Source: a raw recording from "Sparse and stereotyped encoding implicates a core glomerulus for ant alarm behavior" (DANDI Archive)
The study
The authors image odour-evoked calcium signals in the antennal lobe, the brain's first smell centre, of living clonal raider ants (Ooceraea biroi). They ask how alarm pheromones are represented across its glomeruli, and how alike this is between individuals.

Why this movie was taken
It is one of many recordings, across several ants, of alarm pheromones, general odorants or paraffin oil (negative control); it was not chosen for what it shows. Here a worker, 97-104 days into adulthood, gets the alarm pheromone 6-methyl-5-hepten-2-one (48%) from 2.3 to 7.3 s. Olfactory sensory neurons express GCaMP6s (ObirOrco-QF2, 15xQUAS-GCaMP6s), brighter when calcium rises. Right antennal lobe by two-photon; up is lateral, right is anterior, though the picture may be rotated or mirrored. Left: fluorescence, dim planes brightened. Right: rise over the first two volumes, black 0% or less to white +150%; falls are not shown. Maximum projection of 8 of 33 planes, 15 µm apart (35-140 µm deep), so depth is lost. All 40 volumes, about 1.2 s apart, 0-47.18 s; 0.385 µm per pixel. Sideways movement was cancelled plane by plane, but not depth drift or bleaching; movement or drift can cause speckle, patches or bright edges on the right.

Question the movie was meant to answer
Does fluorescence in the antennal lobe change around the odour stimulus, and if so where, when and for how long?

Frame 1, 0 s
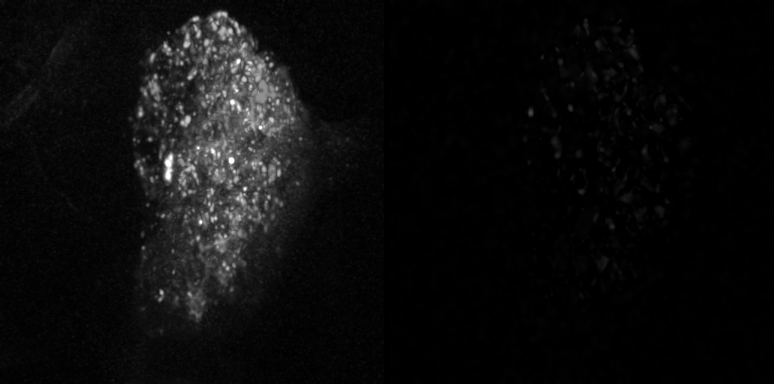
The right antennal lobe is at rest, about two seconds before 6-methyl-5-hepten-2-one arrives. Olfactory sensory neurons in the antenna send their axons here, and GCaMP6s is expressed only in those with the Orco promoter active, so the glow comes from the sensory input and not from projection neurons or local interneurons. In insects generally, neurons sharing an odorant receptor converge on the same glomerulus, and clonal raider ants have around 500 glomeruli. Odorant binding opens receptor–Orco cation channels, spikes travel down the axons, and calcium enters the terminals to release transmitter. A brightening glomerulus would therefore report that its receptor class has been driven; the experiment asks how many glomeruli this alarm pheromone recruits, and for how long.

Resting GCaMP6s fluorescence already outlines the lobe, with axon terminals packed into it as a dense, grainy mass. The very bright puncta probably reflect high indicator content or clumped protein, since they do not stand out in the change map. That map is nearly black across the lobe, with faint scattered specks that fit noise or slight movement, because this volume is itself half of the baseline. No glomerulus shows a clear response yet.

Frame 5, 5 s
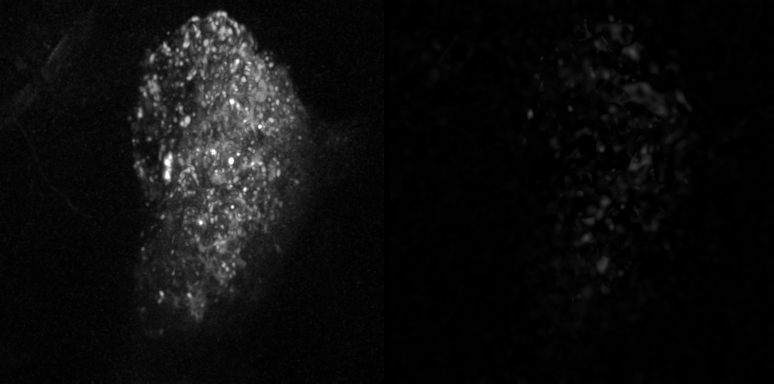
The ant's brain moves briefly before the odour is given, so the faint patches that follow are a poor sign of sensory drive. At 1 s the resting puncta shift, most clearly along the lateral side of the lobe, and by 2 s they are back close to their 0 s pattern. As the first two volumes define the baseline, it blends two tissue positions, and modest apparent rises can appear simply when the tissue swings back. That fits the patches seen from 2 s: a broad band near the anterior-lateral edge (if the stated orientation holds), a small mid-lobe wedge and a cluster farther medially.

Odour may not yet have reached the receptors either. With isopropanol in this same ant, glomeruli start to brighten only at about 5 to 6 s, and with the same kind of olfactometer responses were typically not detected in the first five volumes (PMC11265976). The mid-lobe wedge averages only about +10% and is flat from 4 to 5 s. Resting fluorescence shows no lobe-wide brightening, which weighs against broad, strong recruitment of sensory neurons so far.

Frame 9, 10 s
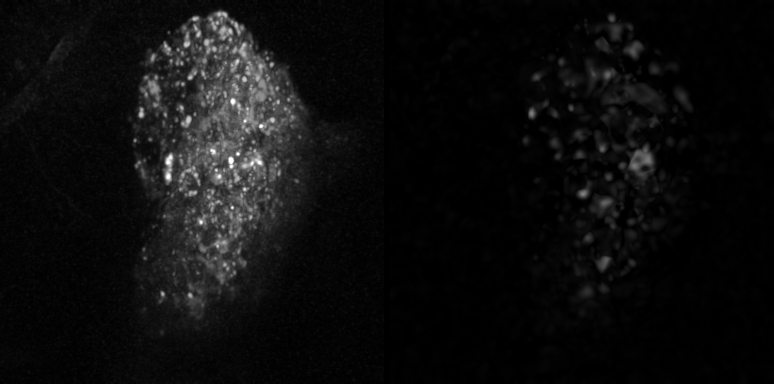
One compact mid-lobe region now gives a clear response, probably calcium entering the sensory terminals of one glomerulus. Its faint wedge stays near +10% through 7 s, reaches about +17% at 8 s and jumps to about +31% by 10 s, filling out into a rounded patch about 9 µm across at half height, with dark gaps. GCaMP6s fluorescence itself brightens at the matching spot while the tissue around it does not, so a local calcium rise fits better than a whole-lobe shift.

The start comes after the odour's nominal end, but that need not make it an off response. Glomeruli in this same ant begin answering isopropanol about 2.5 to 3.7 s after nominal onset, so odour probably reaches the antenna late and may still be there now. Even so, this site begins 2 to 3 s later than those, which points to slow receptor neurons or slow build-up of this odour. The small spots elsewhere also strengthen modestly. They could be drift, and some local depth drift at this site is not excluded.

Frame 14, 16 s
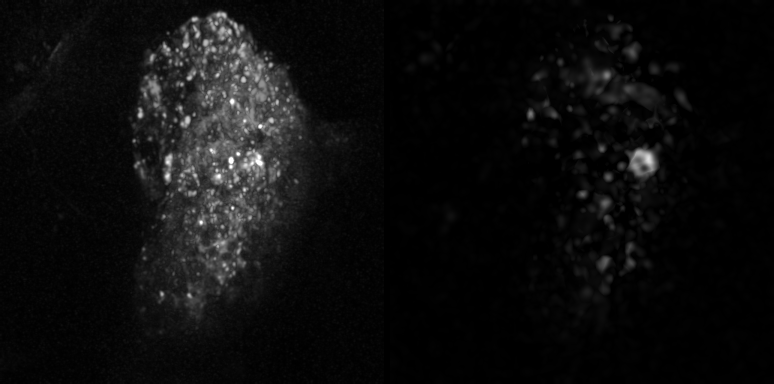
One small mid-lobe region keeps gaining calcium long after the odour's nominal end. The average rise in its patch grows almost evenly, from about +31% at 10 s to +50% at 13 s and +64% at 16 s, nearly nine seconds after nominal offset, with no plateau yet. Its width at half height stays about 9 µm, so the same terminals, probably those of a single glomerulus, are being driven harder rather than activity spreading to neighbours. The faint band and scattered spots elsewhere stay weak or flicker, and some medial ones fade. Because they do not rise with it, simple depth drift becomes a less likely explanation for this patch, though local drift is not excluded.

Such a slow, continuing climb argues against a brief off response. Odour lingering around the antenna, or receptor neurons that keep firing, fits better, with GCaMP6s's slow decay adding only part of the persistence. In fruit flies some receptor-neuron axons also keep calcium raised after an odour ends (PMC5960692). The dark gaps inside the patch do not clearly match bright resting puncta, so what leaves them dim is uncertain.

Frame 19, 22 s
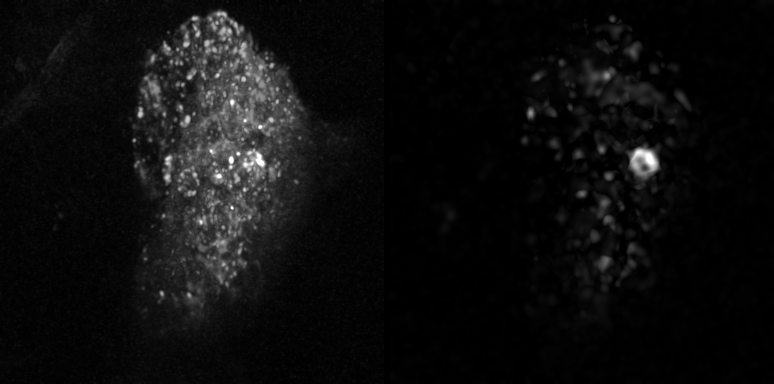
The same small mid-lobe set of sensory terminals, probably one glomerulus, goes on gaining calcium. Its GCaMP6s signal dips at 17 s for a single volume, when the scattered spots elsewhere weaken too, so that dip is probably a small tissue movement. It then climbs from about +69% at 18 s to +89% at 22 s, where parts reach the +150% ceiling almost 15 s after nominal odour offset. The outline barely widens, so there is no sign of recruitment of neighbouring glomeruli, and the anterior-lateral band and scattered spots only flicker.

GCaMP6s would normally decay within a few seconds, so slow indicator decay cannot produce a continuing rise; calcium entry probably continues. The slowness is not peculiar to this trial: in another recording of this ant with the same odour, the same place also climbs for tens of seconds and peaks at about 33 s. Lingering odour could sustain it, but a climb as odour should be clearing may need more. Receptor neurons might be recovering from block by a strong stimulus, or GABAergic inhibition of their terminals might be easing; such inhibition shortens terminal responses in fruit flies (PMC4994068), and neither is tested here. Slow local depth drift could still add to the change.

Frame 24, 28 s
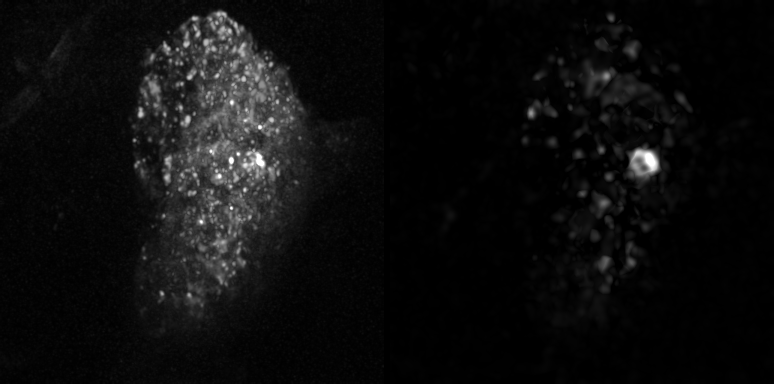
The mid-lobe terminals now hold calcium at a high level, about 20 s after the odour's nominal end. The climb has slowed: the GCaMP6s rise averages about +89% from 22 to 24 s, reaches nearly +100% at 27 s and stands at +95% at 28 s. The gain is on the anterior side of the patch, much of which now sits at the +150% ceiling, so any further rise there would be hidden. The posterior side slips instead, from about +96% at 25 s to +83% at 28 s. No neighbouring glomerulus joins.

Across the site as a whole, calcium entry is probably still roughly balancing removal. Receptor neurons that keep firing, perhaps on residual odour, would do this, but activity unrelated to the odour could too. The opposite trends of the two sides may reflect differences among axons within one glomerulus, or a slight local depth shift. The weak spots elsewhere keep their places and brightness, which suggests small stable offsets from baseline rather than fresh responses.

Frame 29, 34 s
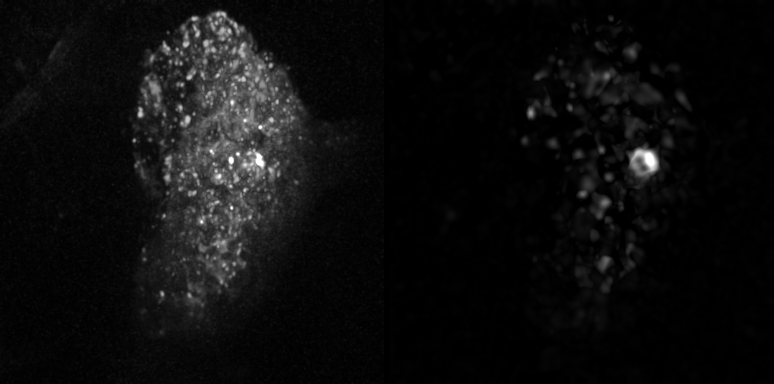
The mid-lobe sensory terminals, probably one glomerulus, keep most of their high calcium from 28 to 34 s, now almost 27 s after the odour's nominal end, but the first signs of a slow decline may be showing. The whole-site rise eases from about +95% to +90%. The anterior side stays at the +150% ceiling, so small changes there are hidden; the posterior part, which lies below it, sinks from about +83% to +75%. Bleaching explains little of this, because the lobe as a whole dims by less than 1% in the same time.

If this is calcium, entry must still nearly match removal, because GCaMP6s would have faded far more within this interval had entry stopped. Receptor neurons still firing, on trapped odour or on their own, remain the likeliest source, and drive may be weakening in some of the axons; a slight depth shift could also tilt the balance between the two sides. No neighbouring glomerulus joins, and the weak spots elsewhere only flicker, so the sustained rise stays private to this one site.

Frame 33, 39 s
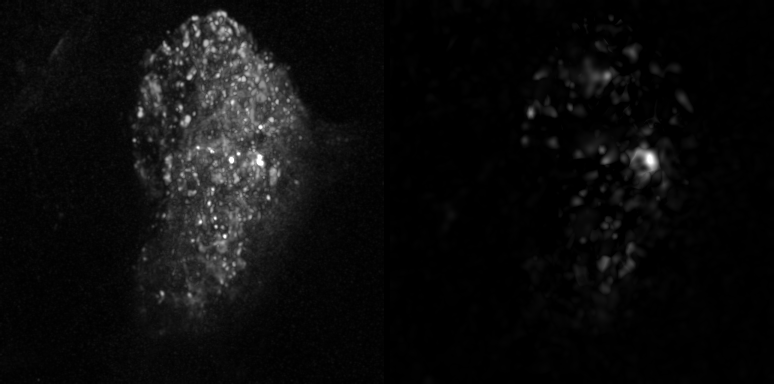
The ant's brain probably moved at 39 s, so the sudden dimming of the mid-lobe glomerulus candidate cannot be read as calcium leaving its terminals. Its rise held steady to 38 s, about 30 s after the odour's nominal end, then shrank within one volume, leaving mainly the anterior core bright. In the same volume, resting GCaMP6s puncta change across the middle and medial lobe: new bright points appear, the anterior-lateral band mostly disappears and several spots are replaced by others, while much of the lateral rim keeps its pattern. Different axon terminals entering the imaged planes would do this, perhaps after muscle or gut movement; a loss of sensory drive would not by itself rearrange the puncta.

The contrast is informative: this shift disturbs many sites at once, whereas the earlier climb stayed at one. That modestly favours a real local calcium rise, without excluding slow local drift. Whether calcium has also begun to fall is unclear.

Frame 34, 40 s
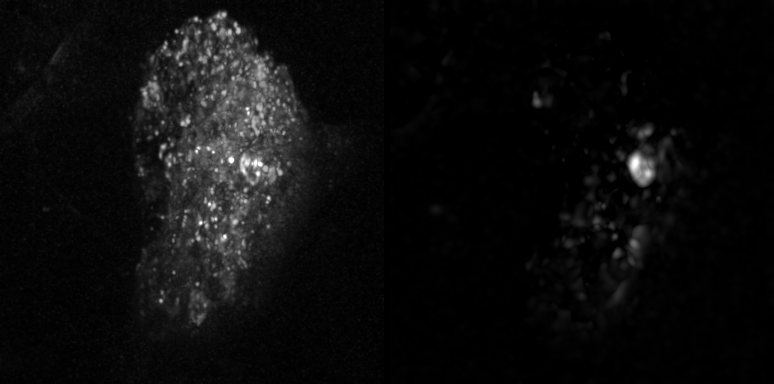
The mid-lobe sensory terminals still hold high calcium about 33 s after the odour's nominal end, and a chance movement of the ant's brain now gives the best evidence for it. The tissue swings to a new position in which the resting puncta resemble those of the 1 s volume, taken just before the odour, more closely than any other earlier volume; the match is closest on the lateral side and looser around the site itself. Most of the lateral specks vanish, as expected of spots caused by the tissue having settled away from part of its baseline position. The mid-lobe site does not vanish: a compact patch about 9 µm across stays bright, and GCaMP6s fluorescence there shows a bright rounded cluster, nearly twice as bright as at 1 s. Depth drift alone would have removed it along with the specks.

The patch sits about 3 to 4 µm posterior and medial to the remnant seen at 39 s, and its strongest part is now on the posterior side. It is likely the same glomerulus cut at another depth, though a neighbour cannot be excluded. Because the cut has changed, its brightness cannot show whether calcium has risen or fallen since 38 s, and the new medial specks are more likely displaced tissue than recruitment.

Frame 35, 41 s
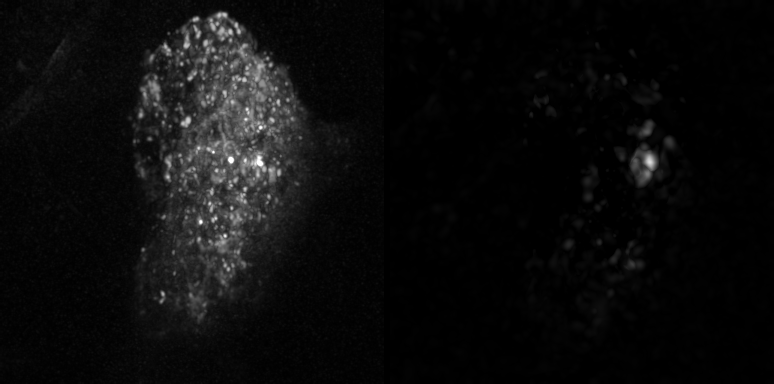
The ant's brain is probably still moving, so the mid-lobe terminals' dimmer signal at 41 s cannot be read as calcium being cleared. The candidate glomerulus keeps nearly the same place and outline as at 40 s, but its brightest part switches from the posterior to the anterior side within one volume, and the rest fades. The rounded cluster in GCaMP6s fluorescence breaks into a few bright points, and puncta change across the lobe. A depth shift that brings different axons of one glomerulus into the imaged planes would do this more readily than drive jumping between them.

Many of the medial specks that appeared at 40 s have faded or been replaced, which supports reading them as displaced tissue. The anterior core resembles the remnant at 39 s, so the tissue may be shifting back and forth. A rise above baseline remains at this site about 34 s after the odour's nominal end, but a real decline could be hidden beneath the movement.

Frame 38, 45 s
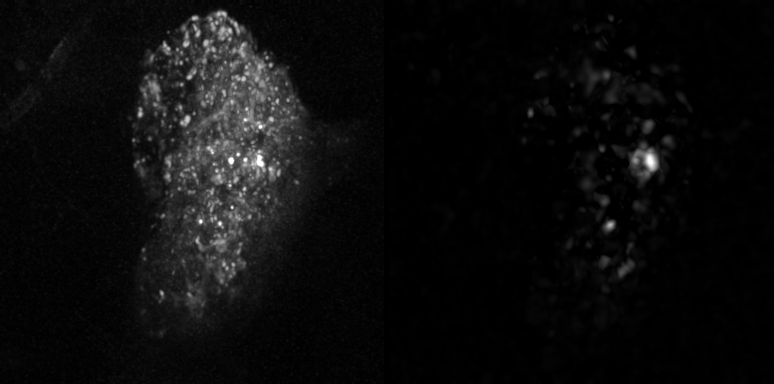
The mid-lobe terminals still show a strong rise about 38 s after the odour's nominal end, and the tissue seems to be drifting slowly rather than jumping. Within the candidate glomerulus, the anterior core brightens steadily from 41 s to about the +150% ceiling at 45 s. The posterior part stays much weaker and the medial tail fades. Calcium could be recovering in some of its axons, but the brain creeping back toward the position it held at 34 s explains this at least as well, because resting puncta return toward that pattern over the same volumes.

Faint specks strengthen across the lateral and medial lobe at the same time, and one compact medial spot grows at 44 and 45 s, close to a resting punctum that becomes brighter. That spot more likely marks a shifted punctum than a newly recruited glomerulus. Slow drift can therefore produce a smooth, local climb, so the steady brightening of these few seconds is weak evidence about calcium. The presence of a rise is better supported than its slope, because the site stayed bright at 40 s when the specks vanished. No return to baseline is visible at the main site.

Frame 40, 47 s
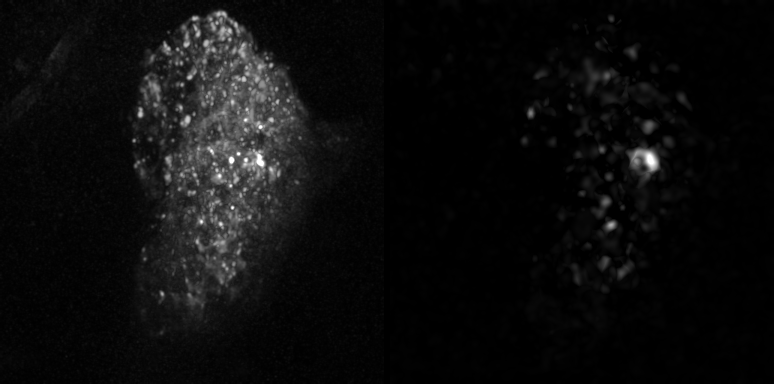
The mid-lobe sensory terminals end the recording still well above baseline, almost 40 s after the odour's nominal end. The site averages about +77%, against about +90% at 37 s. The tissue also seems to be settling: resting puncta largely keep their places from 45 to 47 s, and the compact medial spot stops growing and dims slightly, as expected of a shifted punctum. In the candidate glomerulus the anterior core stays near the +150% ceiling, while the lateral margin brightens so that the rise forms a partial ring around dark gaps. In some insects sensory axons end mainly in a glomerulus's outer shell, but differences in depth or indicator content could also leave such gaps.

Across the movie, one glomerulus-sized site rises late and does not recover, without broad recruitment. A second recording from this ant with 6-methyl-5-hepten-2-one makes the odour the likely cause: the same place brightens from about 11 s, peaks at about 33 s, roughly halves by 50 to 60 s while the tissue holds still, and is mostly back by 140 s. Isopropanol given to the same ant evokes only a brief, weaker rise near the matching place, though those planes align loosely. Paraffin-oil trials at this site are still needed.

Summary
Olfactory sensory neurons carry odour signals from the antenna to antennal-lobe glomeruli, and GCaMP6s reports calcium in their terminals. Before 6-methyl-5-hepten-2-one is given (2.3 s) no site stands out, but the brain shifts briefly at 1 s and swings back by 2 s. The baseline therefore blends two tissue positions, which probably explains the faint patches from 2 s. One mid-lobe site about 9 µm across, probably a single glomerulus, starts to brighten at 8 s and climbs almost continuously to about +100% on average at 27 s, with parts at the +150% ceiling. It stays near +90% to 38 s while its posterior part slowly sinks. No neighbours are recruited.

The brain moves again at 39-41 s. At 40 s the resting puncta come closest to those of the 1 s baseline volume. The scattered specks vanish but the site stays bright, which is the strongest sign within this movie of a real calcium rise. By 47 s the lobe resembles 34 s again and the site averages about +77%.

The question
Yes, fluorescence changes at one compact mid-lobe site: flat near +10% to 7 s, about +31% at 10 s, +64% at 16 s, +89% at 22 s, +90% at 34 s and +77% at 47 s, almost 40 s after nominal offset. The ceiling makes the later values underestimates. The movie ends before recovery. Another recording of this ant with the same odour shows the same place rising from about 11 s, peaking at about 33 s, roughly halving by 50-60 s and mostly back by 140 s. That repeat makes the odour the likely cause and the duration well over a minute there. Broad, strong recruitment is not seen, although only 8 of 33 planes are shown and decreases are hidden. Depth shifts still distort the size of the change, and no paraffin-oil trial of this ant was compared.

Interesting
1. The glomerulus answers late and slowly. Some delay is delivery: with isopropanol in this ant, glomeruli begin at about 5-6 s. The rest may be lingering odour, receptor neurons that keep firing, or easing inhibition of their terminals. In fruit flies, strong odour pulses make receptor neurons fire on after the pulse, and GABA receptors on their terminals shorten the central signal (PMC4994068). I am fairly confident in the rise and its slowness, not in its cause. Measuring odour at the antenna, recording from the receptor neurons and blocking GABA receptors would separate these.

2. The ant's brain moves at 1 s, before the odour, and again at 39-41 s. The first shift cannot be a reaction to this alarm pheromone pulse, so spontaneous movement is enough to explain it, and nothing here ties the second one to the odour. Confidence is high for movement. Filming the antennae and recording muscle activity during odour and control trials would test its cause.

3. The site's anterior side stays brighter than the rest at 34 and 47 s, around dark gaps, while the posterior side starts to fade first. Axons within one glomerulus may differ in drive, or two small glomeruli may adjoin. Confidence is low, because depth matters. Finer depth sampling with a stable red marker would help.

